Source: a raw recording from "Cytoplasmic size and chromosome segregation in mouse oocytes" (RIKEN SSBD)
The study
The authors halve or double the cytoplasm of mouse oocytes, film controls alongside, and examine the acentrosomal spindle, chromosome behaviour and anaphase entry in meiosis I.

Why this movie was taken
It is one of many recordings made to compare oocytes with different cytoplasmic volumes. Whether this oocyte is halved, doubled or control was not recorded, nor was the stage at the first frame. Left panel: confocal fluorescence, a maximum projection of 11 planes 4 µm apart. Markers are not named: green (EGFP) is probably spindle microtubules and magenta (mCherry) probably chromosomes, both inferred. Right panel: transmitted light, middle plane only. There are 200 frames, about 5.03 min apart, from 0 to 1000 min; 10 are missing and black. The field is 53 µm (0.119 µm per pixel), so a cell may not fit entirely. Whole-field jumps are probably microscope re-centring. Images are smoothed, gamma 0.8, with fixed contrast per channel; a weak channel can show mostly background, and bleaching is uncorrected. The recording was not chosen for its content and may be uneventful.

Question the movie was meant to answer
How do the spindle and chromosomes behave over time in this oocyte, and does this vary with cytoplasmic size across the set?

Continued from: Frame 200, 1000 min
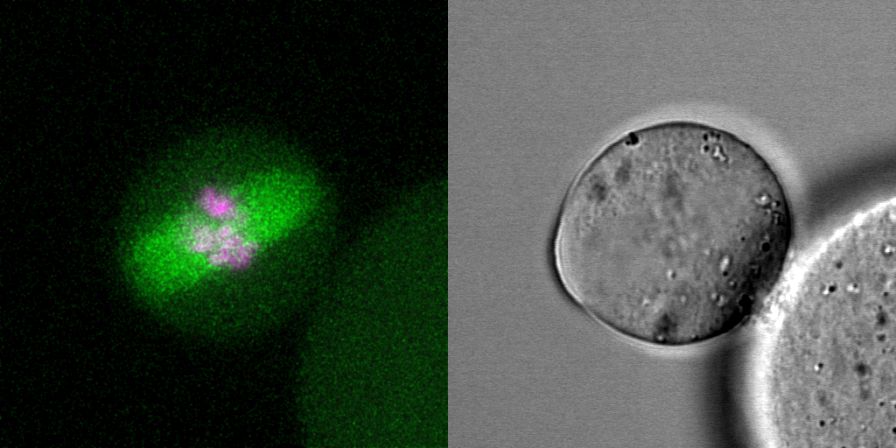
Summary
Without centrosomes, a mouse oocyte builds a spindle around condensed chromosomes, probably through MTOCs and chromatin-derived Ran-GTP. This oocyte's germinal vesicle broke down between 5 and 10 min. Microtubules gathered around the chromatin by 35–40 min, first as a nearly round mass, and stretched into a 33 µm spindle by 85 min. Bivalents stayed scattered to about 126 min and formed a loose band by 211 min, while the spindle became shorter and stouter, about 22 µm by 251 min, moved off centre and lay parallel to the cortex. A metaphase-like plate stood by 377 min. Homologues began separating at about 432–437 min, 7 h after breakdown, probably once APC/C and separase were active. At 442 min two sets lay 15 µm apart while the cortex bulged in two places; by 457 min they were 30 µm apart, one in a large polar body. The microtubule bridge had almost gone by 518 min. The oocyte, then the polar body about 10 min later, assembled meiosis II spindles without visible nuclei. The polar body aligned its chromosomes and showed no anaphase through 1000 min; the oocyte's spindle was last whole at 643 min and left the field by 663 min.

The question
This movie partly answers the question. It shows spindle assembly, slow congression and anaphase I in one oocyte clearly (10–467 min). No laggard is visible at 442 min or from 457 min on; only 447 and 452 min are missing, so brief lagging there, or miscounted chromosomes, cannot be excluded. Tilting affects some measurements, but the shortening between prometaphase and metaphase is mostly real. Whether behaviour varies with cytoplasmic size is not answered. The oocyte was about 54–57 µm across before division, below the usual 70–80 µm (PMC4728387), which suggests reduced cytoplasm, but the treatment is unrecorded and a single cell gives no comparison. Other recordings of the set also lack a recorded treatment. The set would need measured volumes, matched controls and breakdown-to-anaphase times.

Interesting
First, the large polar body built a second spindle (533–543 min) and showed no anaphase to 1000 min. It may have inherited enough cytoplasm and Emi2 to arrest. The spindle and hold are fairly certain, and a polar body in a same-session recording behaved alike, though its chromosomes stayed less aligned; the mechanism is not known. Emi2 depletion, or Mps1 inhibition to remove checkpoint signalling, could separate arrest from delay, and polar body size could be compared across oocyte volumes.

Second, the spindle reached its greatest length before its bivalents congressed, then shortened. In other mouse oocytes a round spindle lengthens gradually (PMC12457643), and a similarly small oocyte from the same session kept a round spindle for hours. The early stretch is certain here; its cause, perhaps an imbalance of KIF11-type sliding and early attachments, is a guess. Spindle length and bivalent position against cell volume across the set would test whether size matters.

Third, the oocyte's half of the central spindle carried less microtubule signal than the polar body's, about half at 467 min and under a third at 508 min. Local cytoplasm may set microtubule stability. The difference is clear here and in the same-session recording, but not in another with a larger polar body; view and depth could contribute. Plus-end tracking and photoactivated tubulin would test it.

Fourth, the polar body's cortex bulged and relaxed beside one spindle pole from 859 to 1000 min. The bulge kept its place by the pole, so rolling alone is unlikely; fluctuating actomyosin is possible, with low confidence. Actin and myosin imaging in 3D, with Ran or myosin inhibition, would test it.

